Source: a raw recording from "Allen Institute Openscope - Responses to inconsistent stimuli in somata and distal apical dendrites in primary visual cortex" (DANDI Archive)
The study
Mice were habituated to head-fixation on a running disc and to visual sequences with consistent features. Inconsistent events were then introduced during two-photon calcium imaging of primary visual cortex pyramidal neurons, in one of four planes per mouse (somata or distal apical dendrites, layer 2/3 or layer 5), to study responses to pattern violations and any change with experience.

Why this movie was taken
It is one excerpt from 50 sessions in 13 mice, not chosen for its content. Awake female mouse 411400 (Rbp4-Cre_KL100;Camk2a-tTA;Ai93, 92 days), session 5 of 6 deposited; layer 5 distal apical dendrites, 20 µm deep. GCaMP6f brightens when calcium rises. Left: fluorescence. Right: dF/F against each pixel's median in this clip, 0% (black) to +64% (white), dim pixels damped. Squares flow leftward (temporal to nasal) at 50 degrees/s throughout; 25% reverse direction from 15.2 to 18.2 s. Mean running speed is 0 cm/s until the last 2 s bin (3 cm/s); pupil diameter averages 0.43 to 0.49 mm. The clip lasts 47.57 s: 160 frames, about 0.3 s apart, each averaging 9 raw frames, so faster changes are blurred. Pixels 1.04 µm; smoothed, authors' motion correction, single plane; may be rotated or mirrored.

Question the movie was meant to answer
Does calcium in these dendrites change during the clip, where and when, and is any change related to the inconsistent flow or to running?

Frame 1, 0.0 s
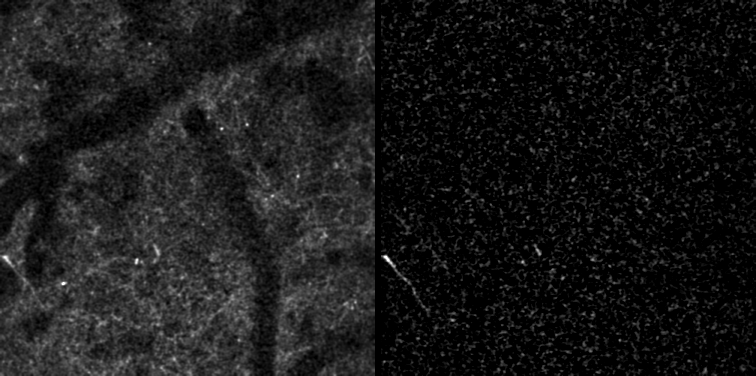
Layer 5 pyramidal neurons send apical dendrites up to layer 1, where their tufts branch just beneath the pia and receive feedback and other long-range input, while visual drive from the thalamus and local cortex arrives largely on deeper dendrites. This plane, 20 µm down, cuts through a dense mesh of GCaMP6f-filled tuft branches, seen as grainy neuropil with a few resolved segments and bright points. Blood vessels contain no indicator and leave the broad dark branching bands. In other work, calcium enters tufts through NMDA receptors and voltage-gated channels during local dendritic spikes, or when somatic action potentials backpropagate. The experiment asks whether a local violation of otherwise consistent visual flow recruits such signals.

At the start, the mouse is stationary and the flow is consistent. Most of the tuft network is near its own baseline, with only scattered noise in dF/F. One dendrite is already active: calcium is raised along a continuous thin process for several tens of micrometres, strongest at the edge of the field and fainter along its length. A short segment farther into the field is also modestly raised. Neither event can be due to the reversal, still 15 s away, or to running. Whether the long branch's signal is local or cell-wide cannot be judged, since its parent trunk is not identifiable here.

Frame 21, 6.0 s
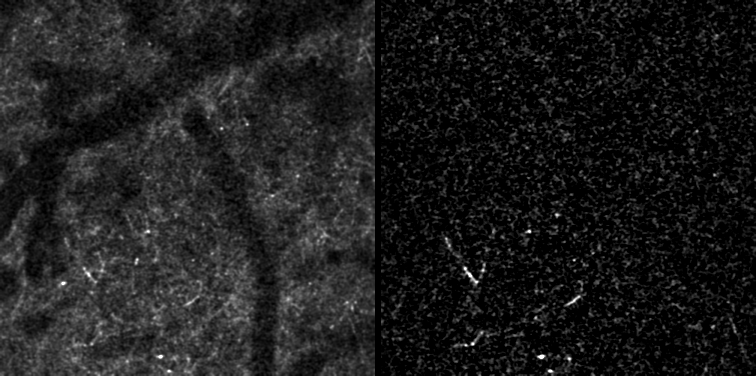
Layer 5 tuft branches fire in brief, separate episodes with quiet between them. The long dendrite active at the start is back at baseline by 0.6 s, when a different set at the field's edge begins to rise; that set is strongest at 0.9 s and nearly gone by 1.2 s. The mesh then stays quiet for several seconds, apart from a small patch beyond the descending vessel at 4.8 s and a lone point at 5.4 s. At 6.0 s several segments, including a V-shaped pair of branches and a curved branch about 110 µm away, rise together with some bright points, mostly on branches not seen active before.

Such rapid loss fits calcium extrusion and GCaMP6f's fast decay. In single labelled layer 5 neurons of mouse visual cortex, sibling tuft branches nearly always rise together and branch-specific events are rare (PMC6974354). The scattered segments raised together are therefore probably parts of one tuft crossing this thin plane, invaded by a backpropagating burst or a dendritic calcium spike; several neurons sharing input could look the same. Most of the network stays at baseline, so activity is sparse. The flow is still consistent and the mouse stationary, so neither reversal nor running is needed for these events.

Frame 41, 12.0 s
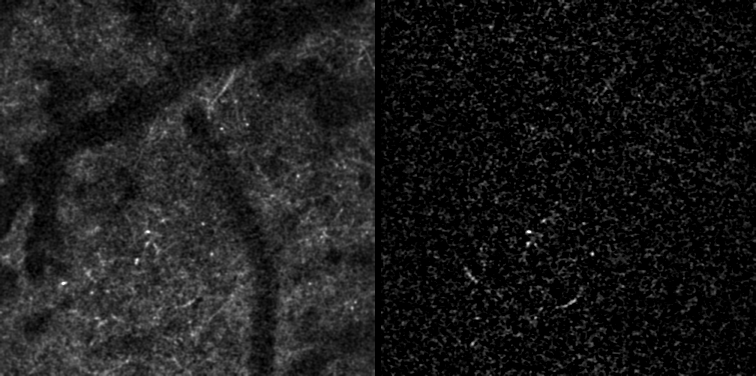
Part of the set of dendrites active at 6.0 s fires again at 11.7 to 12.0 s. All of it had returned to baseline by 6.9 s, and since then only three short, separate pieces were raised, at 9.0 to 9.3 s, followed by a lone point from 10.8 to 11.4 s. At 11.7 s one arm of the V-shaped pair, the curved branch about 110 µm away, a branch near the field's edge and the bright point between them rise together, and they are still raised at 12.0 s. This repeat favours one shared tuft, or cells with common drive, over chance overlap.

The match is incomplete: the branches are dimmer than before even at their peak, the V's other arm and the bright points at the field's edge stay near baseline, and at 12.0 s processes beside the repeated point are newly active. Probably fewer spikes admitted less calcium, leaving the thinner or deeper branches below detection, and a second cell may have joined in. Flow is still consistent and the mouse stationary, so this recurrence is spontaneous or driven by the ongoing flow, not by reversal or running.

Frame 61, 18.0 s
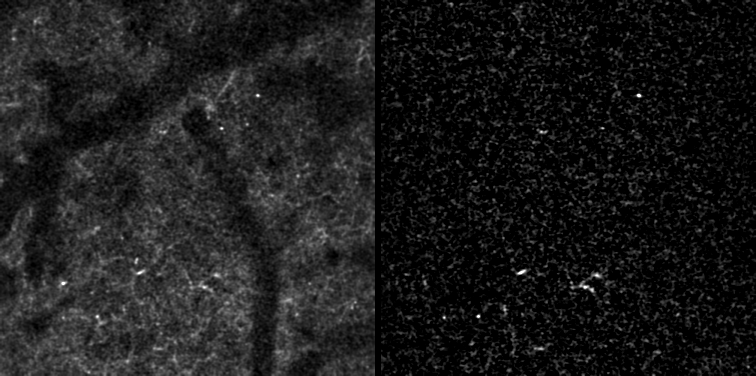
A second, widely spread set of branches fires before the reversal, and during the reversal the whole mesh rises faintly while only a few branches fire strongly. The set raised at 12.0 s is gone by 12.3 s. At 12.6 s different short segments rise together with a thin oblique process across the descending vessel, spanning about 300 µm, and they fade by 12.9 s, under consistent flow and without running. An edge branch rises weakly at 13.8 to 14.1 s, and the tufts are quiet at 15.0 s.

The reversal starts at 15.2 s. From 15.6 to 17.1 s the mesh outside the active branches is about 5% brighter, once background shared with the vessels is removed, and many scattered points are raised at 15.9 and 16.8 s. The mesh is back by 17.4 s although the reversal continues. Weak visual or feedback input spread over many tufts or labelled axons could do this; slight axial movement or other background cannot be excluded. At 17.1 s a pair of neighbouring processes beside a vessel and branches over 100 µm away rise strongly together, and are near baseline by 17.4 s. At 18.0 s a forked branch, a short segment and several points are raised.

The branch events probably reflect brief bursts or dendritic spikes in different tufts, no more frequent than at other times. The diffuse rise is better timed to the reversal, but one reversal cannot establish a link.

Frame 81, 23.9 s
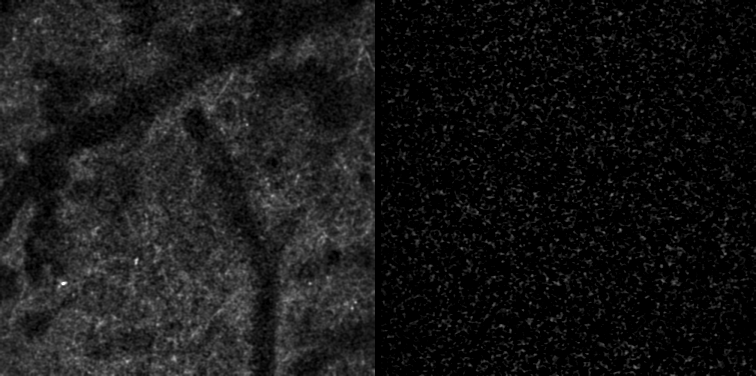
As the flow returns to consistent motion at 18.2 s, tuft branches enter a busier spell in which one familiar set fires three times. The group raised at 18.0 s grows by 18.3 s into about a dozen short pieces across some 130 µm. At 18.5 s the V-shaped pair and the curved branch seen at 6.0 and 11.7 s join in, and only traces remain by 18.8 s. The same set fires again at 20.3 s, strongly and fading by 20.9 s, and once more at 21.8 s, with its signal nearly gone by 22.4 s.

Such faithful repetition favours one tuft or tightly co-driven cells, each time invaded by a brief burst or dendritic spike. A lone point beyond the descending vessel is raised from 19.7 to 20.6 s, starting before the branches; it is probably a separate spine, bouton of a labelled axon or crossing dendrite.

Three firings within about 3.5 s of the reversal's end, against two in the preceding 18 s, could reflect a response to the offset or lingering feedback. The group was already rising before the reversal ended, though, and the V-shaped set also fired under consistent flow, so this spell may be chance. At 23.9 s no branch is raised; the dimmer field is shared with the vessels and so does not report lower calcium. The mouse is still stationary, so running is not involved.

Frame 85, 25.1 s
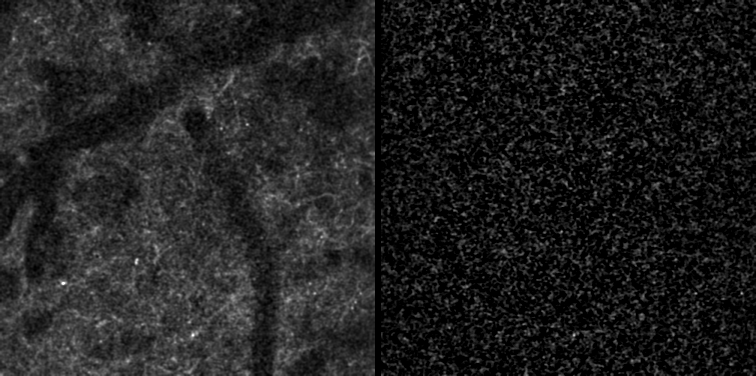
The V-shaped set of tuft branches fires for the sixth time, and a different small group follows at once. At 24.2 s the curved branch near the descending vessel rises strongly, together with a shorter neighbouring piece, one arm of the V over 100 µm away and the bright point between them. By 24.5 s only a faint remnant of the curved branch persists, while points and a short branch across the vessel have become active. All are quiet by 24.8 s. The near-simultaneous rise within each group fits a backpropagating burst or dendritic spike, and the staggered onset suggests different tufts or co-driven cells. Loss within about 0.6 s suggests small, brief calcium entry, probably few spikes.

This set has now fired at 6.0, 11.7, 18.5, 20.3, 21.8 and 24.2 s. It therefore seems to mark one excitable tuft, or a few cells with common drive, that fires both with and without a recent reversal.

The denser dF/F speckle at 25.1 s follows no branches and comes with a brighter background even inside the vessels, so it is not network activation. The mouse is stationary and the flow has been consistent for 6 s, so these events need neither running nor reversal.

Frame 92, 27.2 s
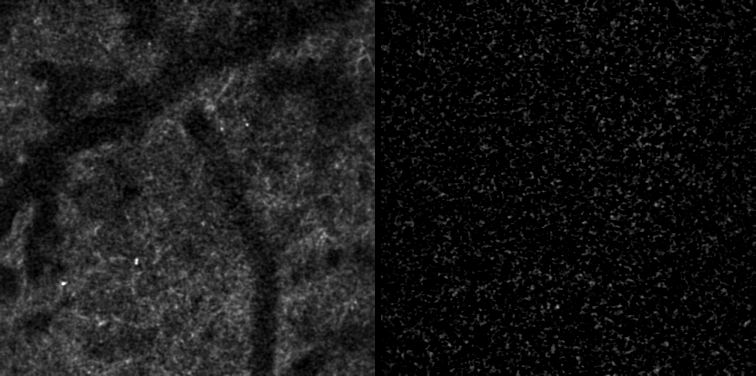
A broad, brief burst of calcium passes through the tuft network and recruits the widespread set that fired at 12.6 s. Only a point and a tiny process are active at 25.7 s. At 26.0 s scattered points and short segments appear, including a process at the field's edge. By 26.3 s segments on both sides of the descending vessel have risen together, over about 300 µm; several, including the oblique process across the vessel, match those raised at 12.6 s. A thick forked group beside the vessel is raised with them but has dropped out by 26.6 s, when the widespread set is stronger and a distant pair of points has joined. The set fades at 26.9 s and is at baseline by 27.2 s.

The wide, shared rise fits dendritic spikes or backpropagating bursts. Because the widespread set fired without the forked group at 12.6 s, and outlasts it here, the two are probably different tufts or co-driven groups with staggered timing. No matching shift of the steady dendrites is evident, so movement is a less likely reason for the changing membership. Most of the mesh shows no strong branch signal, so this is not a network-wide event. With the mouse stationary and flow consistent for 8 s, neither running nor reversal is needed; ongoing flow or internal drive could suffice.

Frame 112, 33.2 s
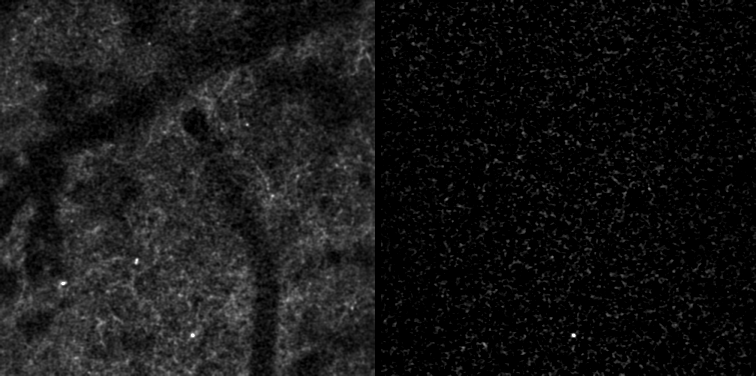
Several different sets of tuft branches fire in turn, and at least three of them have fired before. Faint processes near the field's edge are raised at 28.1 s, scattered segments and a lone point at 29.0 s, and the mesh is quiet from 29.3 to 29.6 s. At 29.9 to 30.2 s a forked branch, several short thick pieces and a long process rise strongly together, along with a segment across the descending vessel roughly 200 µm away; several of these sites were raised at 18.3 s. They are back near baseline by 30.5 s. At 31.1 s the V-shaped pair and curved branch fire for the seventh time. At 32.3 s the cluster at the field's edge that fired at 0.9 s is strongly raised, and at 32.6 s a looser group and a thin process across the vessel join it.

The abrupt, shared rise of scattered pieces again fits backpropagating bursts or dendritic spikes, and the return of the same combinations suggests that a limited number of tufts, or co-driven groups, take turns. The single point left at 33.2 s lies where a tiny process was active at 25.7 s, so it is probably a real spine, bouton or crossing dendrite active again. The mouse is stationary and flow has been consistent for more than 10 s, so strong events clearly need neither reversal nor running.

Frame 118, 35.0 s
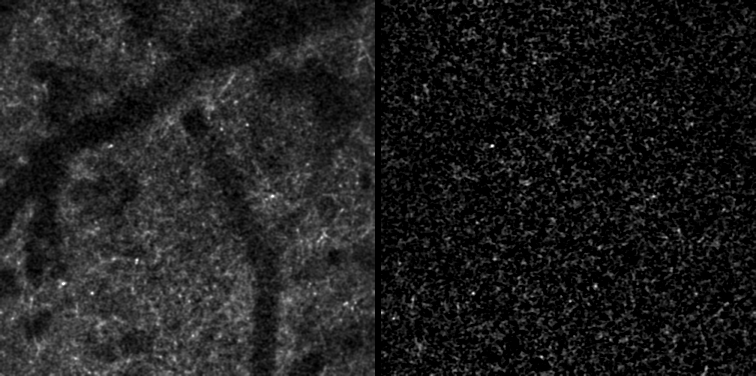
The tuft network is in one of its quieter stretches, with no strong branch event in nearly 2 s. The lone point seen at 33.2 s is gone by 33.5 s, while other bright points nearby are unchanged. Many branches in this field also lose most of their signal within 0.3 s, so the drop fits a very short calcium event in a spine, bouton or crossing dendrite. No branch is clearly raised through 34.4 s. At 34.7 s a short process at the field's edge, beyond the descending vessel, rises together with a small spot across the large vessel, and by 35.0 s only a trace of the process remains. This again fits small, brief calcium entry, but two sites are too few to assign to one cell.

At 35.0 s more than a dozen isolated points are raised and the mesh as a whole is slightly brighter, beyond the background it shares with the vessels. Steady points and vessel width are little changed, so weak, scattered activity is a reasonable reading, although a small depth shift remains possible. It resembles the faint rise seen during the reversal but is shorter, and it comes under consistent flow, so such diffuse rises do not require a reversal. The mouse is still stationary, so running is not needed either.

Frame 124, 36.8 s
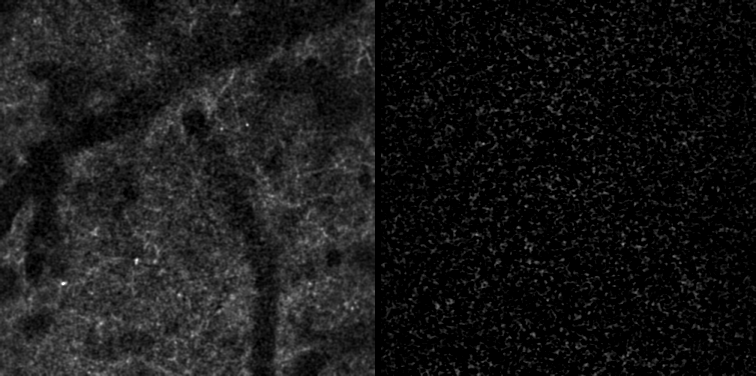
The V-shaped set of tuft branches fires for the eighth time and is nearly silent again within about 0.3 s. At 35.3 s only scattered points are raised, mainly near the field's edge. At 35.6 s the curved branch, shorter pieces beside it, one arm of the V about 100 µm away and several points rise strongly together, as at 6.0 s and in later repeats. By 35.9 s only a trace of the curved branch and a few points remain. This again fits a brief backpropagating burst or dendritic spike in one tuft or co-driven cells. One edge point is raised before, during and after the branches. It was also raised with them at 6.0 s but was absent from several repeats, so it could be a spine or bouton receiving or carrying related input, or simply a separate cell.

At 36.2 s a different small patch and point are raised, too local to call a tuft-wide event, and all are gone by 36.8 s. Other bright points keep their usual brightness, so this silence probably reflects low calcium rather than a change of depth. The mouse is stationary and flow has been consistent for over 17 s, so this burst needs neither running nor reversal.

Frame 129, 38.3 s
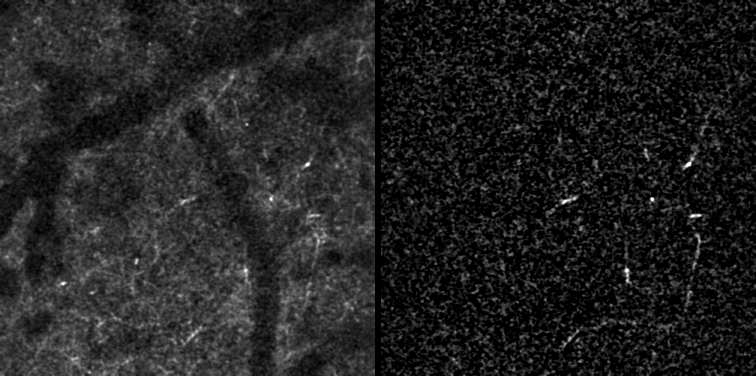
After more than a second of near silence, calcium rises almost at once across one of the widest sets of tuft branches in the clip. Only small, separate processes at the field's edge are faintly raised at 37.4 and 37.7 s, and each has faded by the next frame. By 38.3 s, segments on both sides of the descending vessel, a long thin process across it and a curved branch are raised together over more than 200 µm. This abrupt, shared rise fits a backpropagating burst or dendritic spike, in one large tuft or several co-driven cells; no earlier episode shows this combination of branches. A bright point beyond the vessel is raised too, but it was also active around 20 s and at 28.4 to 29.0 s without these branches, so it is probably a separate spine, bouton or crossing process.

One of the brightest segments already shows a tiny spot at 38.0 s. It could mark local input preceding the wide event, or simply its onset caught late in that frame's average. The denser speckle comes with a brighter background even inside the vessels and does not explain such strong branches. The mouse is stationary and flow has been consistent for 20 s, so this burst needs neither running nor reversal.

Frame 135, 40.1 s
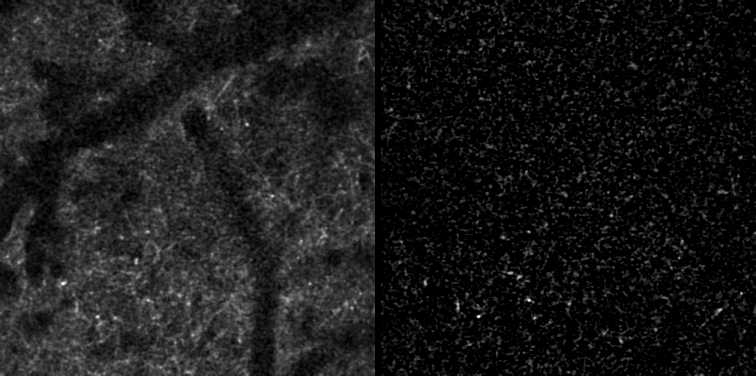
The wide burst collapses within about 0.3 s and two familiar sets of branches fire in its place. By 38.6 s every branch raised at 38.3 s is near baseline, but the bright point beyond the descending vessel stays raised until 39.2 s and is nearly gone by 39.8 s. This longer course fits a spine, bouton or crossing process independent of the burst.

At 38.9 s the curved branch of the V-shaped set and a piece beside it are raised with a point, without the V itself, and the curved branch persists at 39.2 s; a weak event may have invaded only part of that tuft. At 39.8 s the widespread set fires for the third time, after 12.6 and 26.3 s: short segments and points rise together with the oblique beaded process across the vessel, spanning roughly 300 µm, and are mostly faded at 40.1 s. Two beads beside that process were already raised at 39.2 and 39.5 s, as they were from 15.9 to 17.1 s without it. This makes them more likely spines or varicosities of a labelled axon with their own activity than the start of the branch's event. Flow is consistent and the mouse stationary, so neither reversal nor running is needed.

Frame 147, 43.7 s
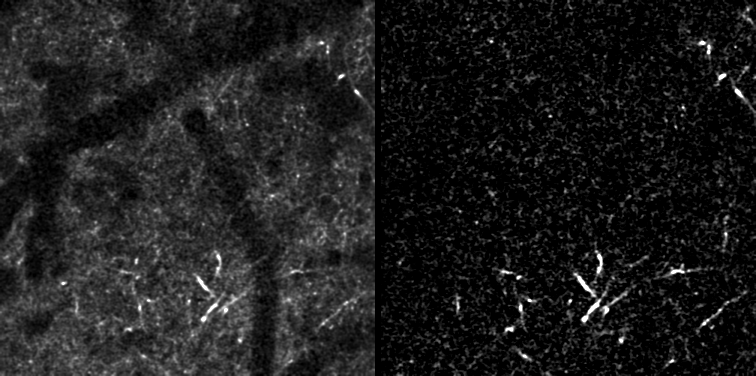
The most extensive tuft event so far arrives at 43.4 to 43.7 s and combines the widespread set with other groups. The last traces of the 39.8 s event are gone by 40.7 s. At 41.3 s a long process and other segments at the field's edge are raised with a point. At 41.6 to 41.9 s the V-shaped set fires for the ninth time, and by 43.1 s little more than a single point remains.

At 43.4 s thick forked branches beside the descending vessel begin to rise, together with some short pieces. At 43.7 s they are bright, the widespread set of 12.6, 26.3 and 39.8 s is raised on both sides of the vessel, and a beaded cluster at the field's corner, about 270 µm from the forked branches, is strongly raised too. The forked branches also rose with the widespread set at 26.3 s, but that set fired without them at 12.6 and 39.8 s. So they probably belong to different tufts that sometimes share a burst of input, each invaded by backpropagating spikes or a dendritic spike. Even now the clearly raised sites cover only about 1% of the imaged field.

The mouse is still stationary and the reversal ended 25 s ago, so neither is needed.

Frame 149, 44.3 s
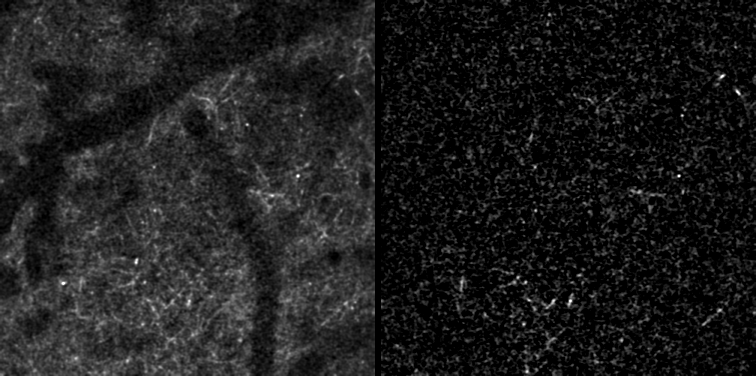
The wide tuft event ends in a sequence, so it was probably not one uniform spike in one cell. The thick forked branches beside the descending vessel, first to rise, lose most of their signal by 44.0 s. The widespread set, including short pieces and the oblique process across the vessel, is as strong or stronger at 44.0 s and fades by 44.3 s; the beaded cluster at the field's corner stays bright at 44.0 s and is still raised at 44.3 s. At 26.3 to 26.9 s the forked branches likewise dropped out while the widespread set carried on. This repeated order fits two or more tufts driven in close succession better than compartments of one tuft clearing calcium at different rates, although that remains possible.

A short segment beside the forked branches is bright at 44.0 and 44.3 s; it rose with the widespread set at 12.6 and 39.8 s too, so it is probably part of that set. Faint branches become visible around the end of the descending vessel at 44.3 s. They could be weakly active dendrites or ones brought into the plane by a slight depth shift. The mouse is still stationary and the flow consistent.

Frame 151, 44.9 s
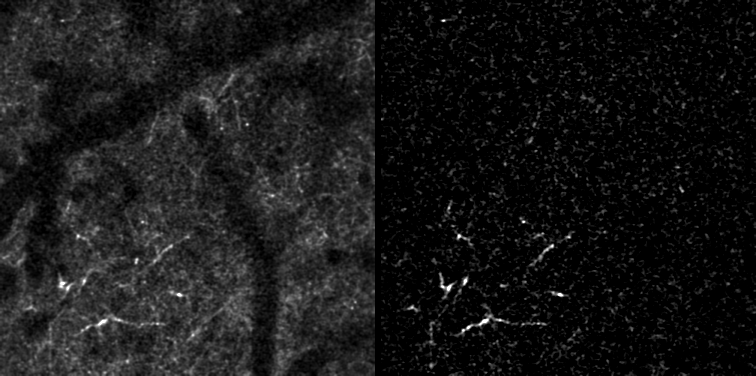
A compact group of tuft branches not seen in any earlier episode fires strongly within 0.3 s of near silence. By 44.6 s the last traces of the previous wide event are gone and only one short segment is raised. At 44.9 s a dendrite is raised along roughly 90 µm, together with a forked cluster, an oblique branch and several shorter pieces, nearly all within about 200 µm. This shared onset fits a backpropagating burst or dendritic spike in one tuft, though co-driven neighbours remain possible; that most pieces lie on one side of the descending vessel does not help decide, since a tuft can branch past a vessel. The segment raised at 44.6 s is fading as the others rise, so it probably fired separately rather than triggering them.

The signal is far too strong, and the vessels too unchanged, for axial movement to explain it. The flow has been consistent for over 26 s. Recorded running appears only in the final bin, from 46 s, so preparation for movement is a possibility this single event cannot test.

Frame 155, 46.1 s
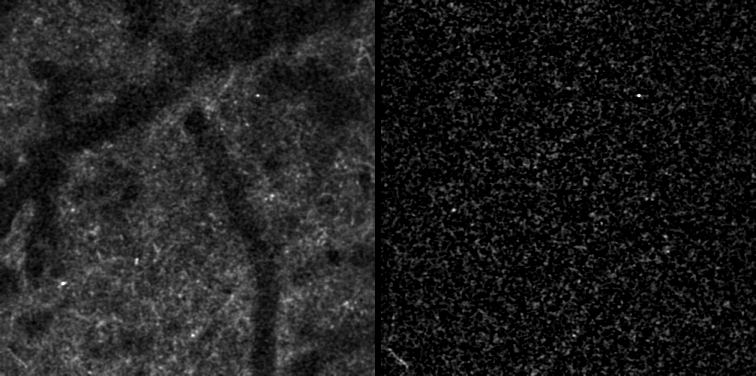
The compact group's calcium signal collapses within about 0.3 s, and another dendrite fires before the mesh falls nearly silent. By 45.2 s every branch raised at 44.9 s is near baseline, while a short thick segment is strongly raised, continuous with a fainter thin process that runs on across the descending vessel for over 100 µm. The same process was raised in the wide burst at 38.3 s, so it has probably fired again, this time without most of its former partners. This suggests that the 38.3 s burst joined several cells, although a weaker event in one tuft could also leave the other branches below detection. The brighter thick part could mean local input or simply more of the branch lying in the plane.

By 45.5 s this dendrite is nearly silent too. A lone point near the large vessel, active on its own at 10.8 to 11.4 s and again around 18 s, outlasts it to 46.1 s; it is probably a separate spine, bouton or crossing process. Another point and a small edge process are raised at 45.8 s. Only small signals remain as the bin with recorded running begins at 46 s, too early to judge any running effect.

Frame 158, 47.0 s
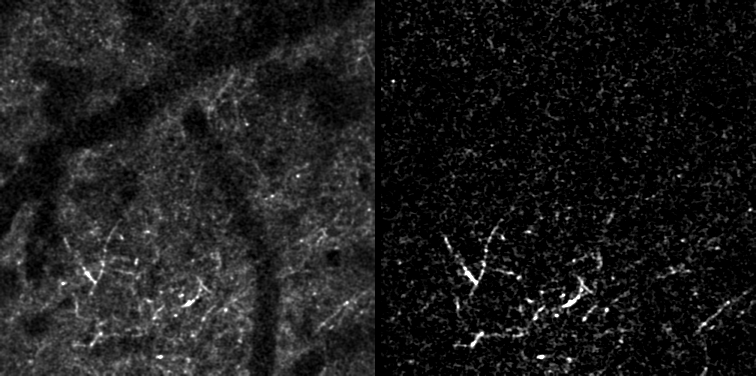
In the bin with recorded running, the V-shaped and widespread sets, which had mostly fired apart, are active together, and the event builds up rather than flashing on. By 46.4 s the earlier edge process has gone silent, while parts of both sets, several points and the oblique process across the descending vessel are raised. All strengthen at 46.7 s. By 47.0 s the V-shaped pair and the curved branch with a side arm are very bright, a long thin process has joined, and activity spans about 300 µm. More separate sites are raised than at any earlier moment, and the mesh outside the active branches is also some 7 to 9% brighter, beyond the background shared with the vessels. Growth at sites already active suggests repeated bursts or dendritic spikes summing calcium in several co-driven tufts.

Running could contribute: in other work locomotion raised calcium in layer 5 tufts of visual cortex (PMC6974354), probably through arousal-related or motor input. The 43.7 s event reached a similar extent while the mouse was stationary, however, and the exact time of running within the bin is not known. Since these branches had fired repeatedly before, movement into the plane is a poor explanation for them, though it may add to the fine signals. One bout cannot separate these. The reversal ended almost 29 s ago, so it is an unlikely cause.

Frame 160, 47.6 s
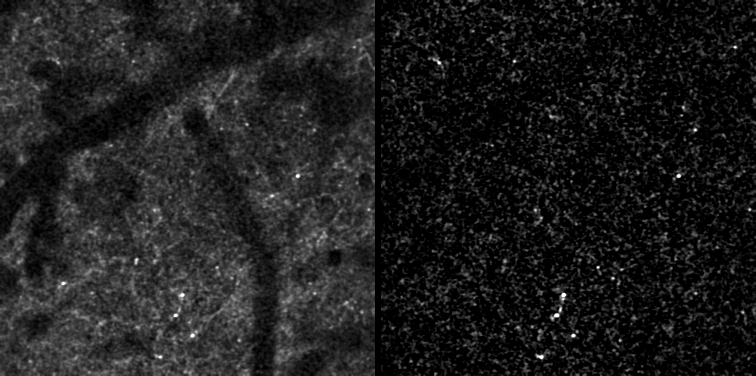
The wide tuft event fades over about 0.6 s, but the mesh has not returned to its resting level when the clip ends. By 47.3 s the V-shaped pair and the long process across the descending vessel are much weaker, while the curved branch stays clearly raised; by 47.6 s these branches are near baseline. This fits rapid calcium clearance after brief bursts or dendritic spikes. Many small points remain raised, however, including the edge point that joined the V-shaped set before, and the mesh is still about 9% brighter beyond the background shared with the vessels. Continued weak input during running could cause this, as could slight movement, and the recording stops too soon to say whether it lasts.

Two beads beside the curved branch, already raised at 47.0 s, outlast it and are now joined by a thin link. They probably belong to a separate dendrite or labelled axon still active.

Across the clip, a few recurring groups of branches fire briefly before, during and after the reversal, with wide events while stationary. No branch group is tied clearly to the inconsistent flow. The faint, diffuse rise during it is the best-timed change, but one reversal cannot establish it and one short running bout cannot test locomotion.

